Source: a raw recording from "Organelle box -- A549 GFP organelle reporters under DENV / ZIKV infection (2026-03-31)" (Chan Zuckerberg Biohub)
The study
Live A549 human lung adenocarcinoma cells, each well carrying one GFP-tagged organelle marker, were imaged in 3D on a spinning-disk confocal in two uninfected wells, a Dengue virus well and a Zika virus well. The collection allows organelles to be compared across these conditions over time.

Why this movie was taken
It is one of 9 fields from the Zika virus well (D3) with this marker; there are also 9 Dengue fields (C3) and 17 uninfected fields (A3, B3). It was not chosen for what it shows and may be uneventful. Left panel: GFP-tagged EEA1, a marker for early endosomes, as a maximum projection that may not span the cells' whole depth (gamma 0.7; brightest parts can saturate). Right panel: label-free phase of the same field, one plane. Scale 0.352 µm per pixel. There are only 4 frames, at 0, 6, 12 and 18 h after the first; filming began a few hours after virus was added, dose not given. No channel reports which cells are infected. Cells can move, divide or detach unseen between frames. Bleaching, drift and focus are not corrected. Fields of one well may overlap and are not independent replicates.

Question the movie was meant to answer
Do the EEA1 signal and the cells' number, shape and appearance in phase change over 18 h in the Zika virus well, and if so how, compared with uninfected wells?

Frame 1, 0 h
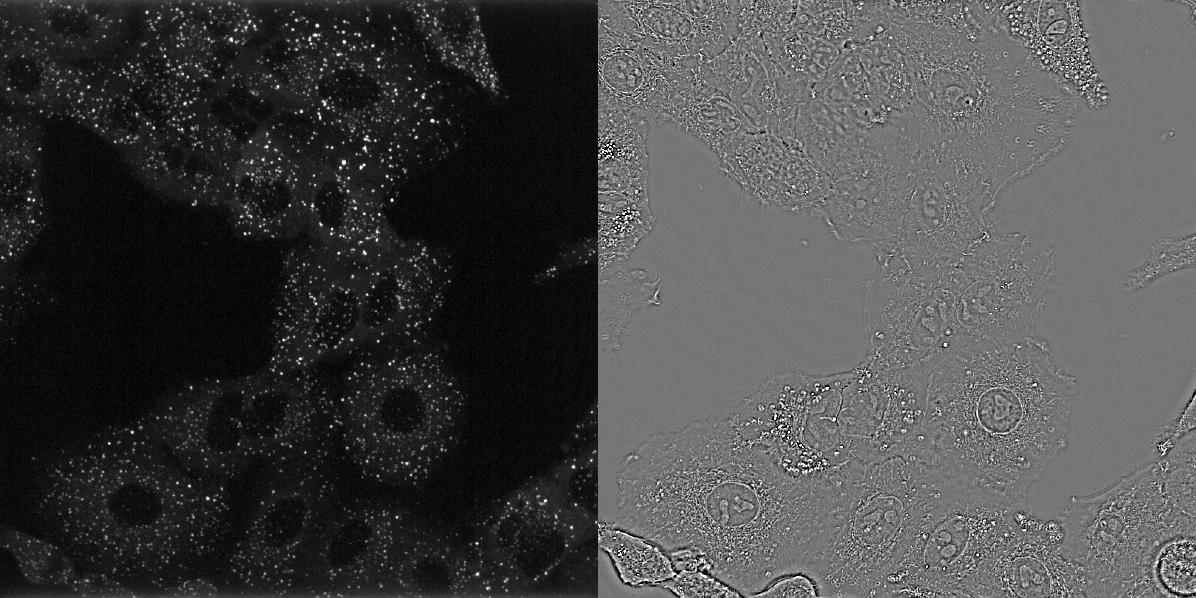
These A549 cells are running a normal-looking early endocytic system, with no obvious sign of infection yet. EEA1 is a tether. Rab5 and the lipid PI3P recruit it from the cytosol to early endosomes, where it helps incoming vesicles dock and fuse before cargo is recycled or sent toward lysosomes. The frame fits that division: many separate EEA1 puncta fill each cytoplasm, about six per 100 µm² of cell, over a faint diffuse haze that is probably the unbound pool. Nuclei stay dark; the few dots over them probably lie above or below in the projection. Endosomes are brighter in the upper sheet than in the lower group, so cells already differ in expression, endosome loading or focal height.

In Vero cells, Zika virus enters by clathrin-mediated endocytosis, meets EEA1 endosomes within minutes and fuses later, in acidic late endosomes (PMC6500006); flaviviruses then replicate on ER membranes. Filming began hours after virus was added, so much of the first entry has probably passed. The movie mainly tests whether replication and cell stress later disturb endosomes or kill cells.

Most cells are flat and spread in connected sheets beside open substrate, with visible nuclei and nucleoli. In the lower group, refractile granules or vacuoles ring two or three tightly abutting nuclei, in one multinucleate cell or in close neighbours. Another cell at the field's lower edge is round, perhaps mitotic or detaching. Similar granules and round cells occur in uninfected wells, so neither identifies infection.

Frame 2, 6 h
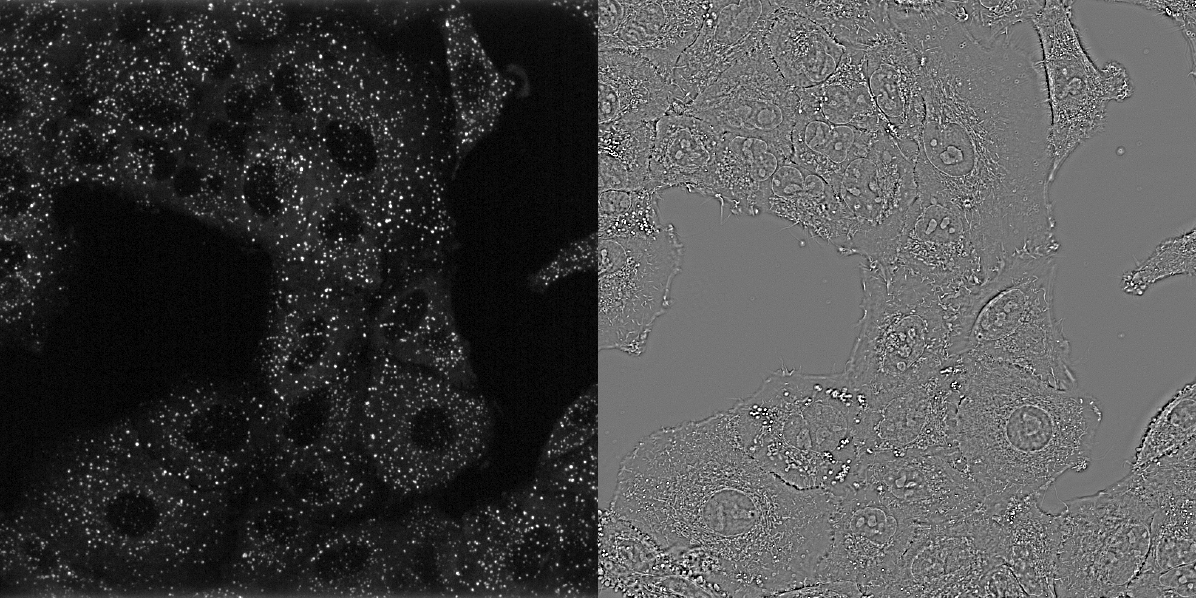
The cells are still behaving like a healthy, motile epithelium: they crawl, spread and pack together while their early endosomes stay intact. The narrow bridge between the upper and lower groups has filled out into a broader sheet, and a cell at the left margin has extended into open substrate. More compact cells with clear nuclei now occupy the upper sheet, through division, immigration or both; six-hour gaps cannot separate these. The rounded cell at the lower edge is no longer there, and flat cells fill that area, so it may have respread, divided or left.

EEA1 remains on many separate puncta throughout the cytoplasm, without collapse beside nuclei or obvious swelling, so Rab5/PI3P-dependent recruitment is probably still working. Puncta look slightly brighter in some lower cells, but focus or cell thickness could explain that.

Refractile granules persist in the lower group without spreading widely. Widespread virus-induced damage is not evident, though infection without visible injury remains possible.

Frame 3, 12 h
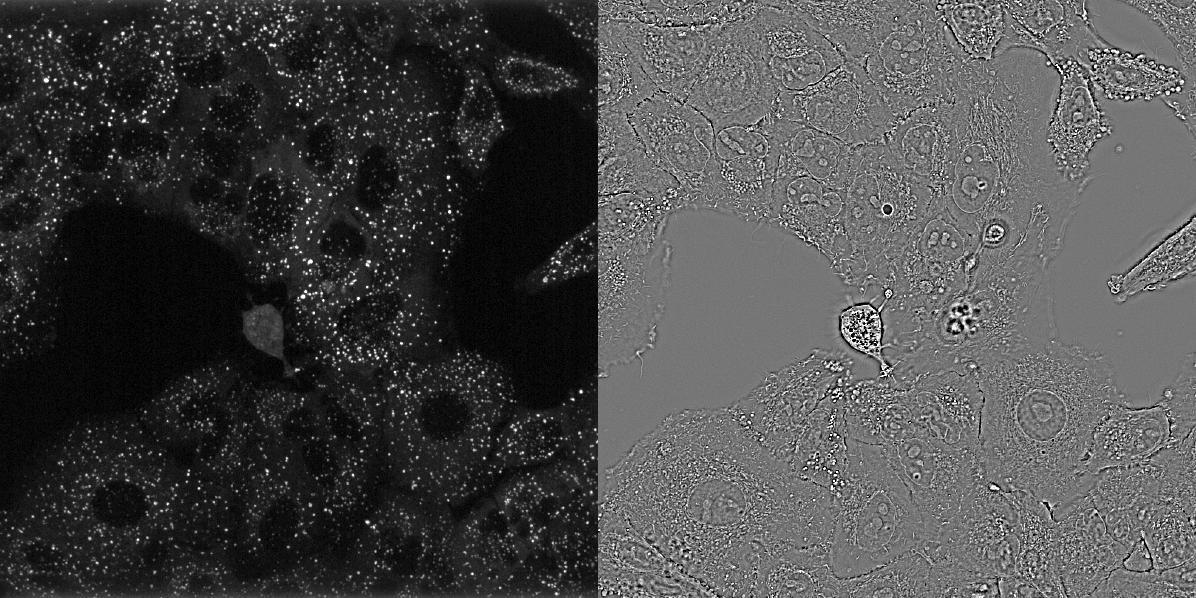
One cell in the narrow bridge is probably dying, while most of its neighbours keep normal endosomes. It has shrunk to a granular, pitted teardrop of roughly 19 by 14 µm held by thin tails, with space around it where flat cells lay at 6 h. Its EEA1 signal is now a strong, almost even haze, about three times that of typical cytoplasm here, with almost no puncta. Shrinkage and thickness would raise the haze, but height alone is a weak explanation for the missing puncta, because rounded, thick cells in uninfected wells still show many. EEA1 has therefore probably come off its endosomes, as expected if PI3P, active Rab5 or cell energy falls; in other cells, blocking PI3P synthesis releases EEA1 within minutes without destroying it (PMC8946653).

Beside it, dark refractile bodies cluster over a cell's nucleus and a round body with a tail lies nearby. These could be vacuoles, debris or engulfed fragments. That cell still has abundant puncta, densest on one side of its nucleus.

Elsewhere, the sheets persist and spread, and EEA1 stays punctate. Two compact cells now sit at the upper right where one stood apart, through division or migration. One apparent death fits Zika injury, but ordinary culture loss fits as well: an uninfected field also holds a shrunken, pitted body with diffuse, nearly puncta-free EEA1.

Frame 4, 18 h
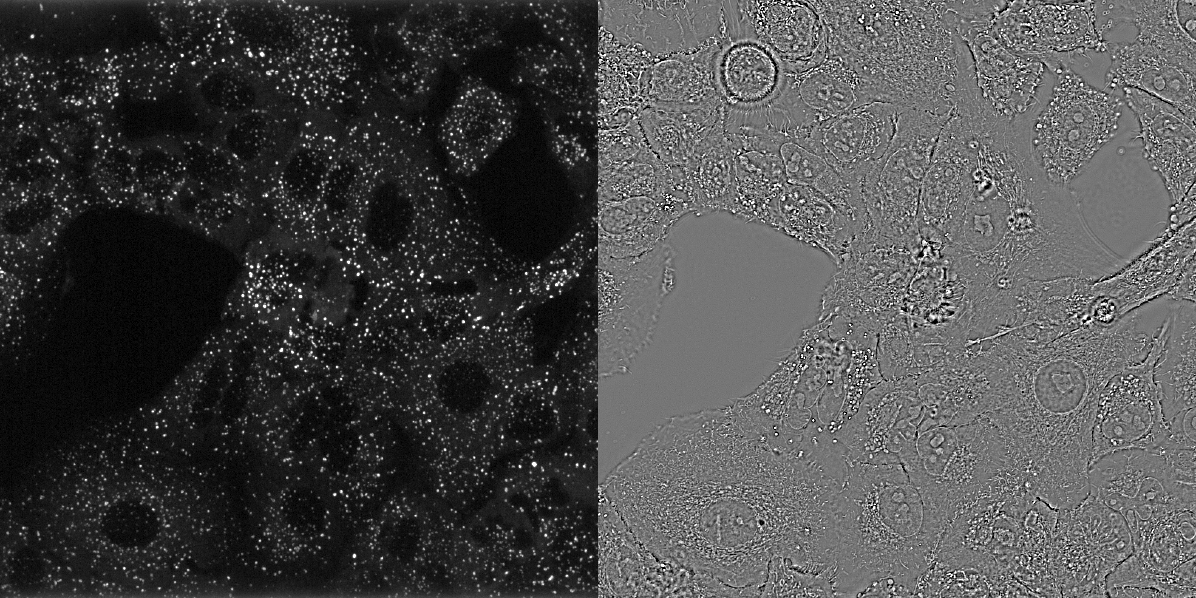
The sheet has closed around the site of the apparent death, and surviving cells keep punctate early endosomes. The shrunken cell is no longer at the bridge margin. A granule-bearing cell or pair with abutting nuclei, probably the one that lay just below, now fills that spot and helps form a continuous edge. Just inside the bridge, a clump of refractile material overlies a hazy EEA1 patch with few puncta, diffuse like the dying cell's signal at 12 h but only about half as bright. It may be that cell's remains, lying on or engulfed by neighbours, or a second failing cell; six-hour gaps cannot tell. Next to the patch, a cell carries crowded, bright EEA1 puncta, so its endosomes gather locally instead of losing the tether.

On the right, spreading cells have joined the formerly isolated elongated cell, enclosing a smaller patch of bare substrate. A round cell in the upper sheet is probably mitotic: it stands on retraction fibres like the rounded cells in uninfected wells and keeps many EEA1 puncta over a dim haze, unlike the dying cell. No chromosome plate is visible to confirm it.

Refractile bodies now sit at several places in the bridge and beside the nucleus of the large flat cell above it, suggesting local stress or debris. Zika induces vacuoles in neural progenitors (PMC9555206), but these bodies are not specific. The field shows growth and limited, local damage, without general endosome collapse; attributing the damage to Zika requires an infection label.

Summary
EEA1 is recruited from the cytosol to early endosomes by active Rab5 and PI3P, and there it tethers incoming vesicles so that cargo can be sorted. Throughout the movie, most A549 cells keep this system running: EEA1 stays on many dispersed puncta over a faint haze, at 6 to 7 per 100 µm² of cell from 0 to 18 h, without general clustering, swelling or loss. The cells meanwhile crawl, spread and pack together, and their cover rises from about 70% to 90% of the field. The bridge between the upper and lower groups broadens by 6 h, more compact cells occupy the upper sheet, and by 18 h the sheet has joined cells on the right. Division probably contributes, but immigration cannot be excluded.

Damage is local. At 12 h one bridge cell has shrunk and its EEA1 is almost wholly diffuse, so it is probably dying. By 18 h it has gone from that position, the margin is continuous, and refractile material overlies a dimmer hazy EEA1 patch nearby. A round cell at 18 h keeps its puncta and is probably mitotic.

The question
The movie answers this partly. Within this field, the EEA1 pattern changes little in most cells; puncta brighten by about a fifth, mostly by 6 h, but another field of the same Zika well shows no such rise, so focus is a likely cause. Cell cover and apparent number rise, while most cells stay flat with clear nuclei. Four uninfected fields from two wells behave much the same: cover rises from 54-71% to 73-95%, and puncta density from 5-6.5 to 6-8 per 100 µm². The exceptions here are the shrunken cell at 12 h and the refractile bodies in and near the bridge at 12 and 18 h. Comparable clusters over nuclei were not obvious in those uninfected fields, but one held a shrunken, pitted body with diffuse EEA1 from the start, so a dying cell is not a Zika signature. Little death would not be surprising: in one study, ordinary A549 cells kept their confluence for six days after a low Zika dose (PMC7349056). The field argues against widespread cell loss or endosome collapse by 18 h, not against infection or subtler effects, because no label identifies infected cells and few fields were compared.

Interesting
1. The shrunken cell at 12 h has diffuse EEA1. Thick, rounded cells elsewhere keep visible puncta, so rounding alone is an unlikely cause; loss of PI3P or active Rab5 during death could release the tether. I am moderately confident that it is dying, less so about the mechanism. Image full-depth stacks every few minutes with a PI3P probe and a caspase or membrane-integrity dye.

2. Refractile bodies appear in cells around the death site at 12 and 18 h, and at 18 h a cell beside the hazy patch has crowded, bright EEA1 puncta. Neighbours may be engulfing fragments, or forming their own vacuoles; confidence is low. Label membranes of a subset of cells, track their fragments, and test for LAMP1 and acidification, alongside a viral antigen stain.

3. Two very large, flat cells in the lower group seem to persist with a single large nucleus at every time point, while compact cells accumulate elsewhere. They may be polyploid, senescent or slow-cycling. Very large flat cells, some with several nuclei, also occur in uninfected wells, so this is probably a trait of the culture. Their persistence is fairly clear, the cause speculative. Measure DNA content, EdU uptake and p21, and compare wells.

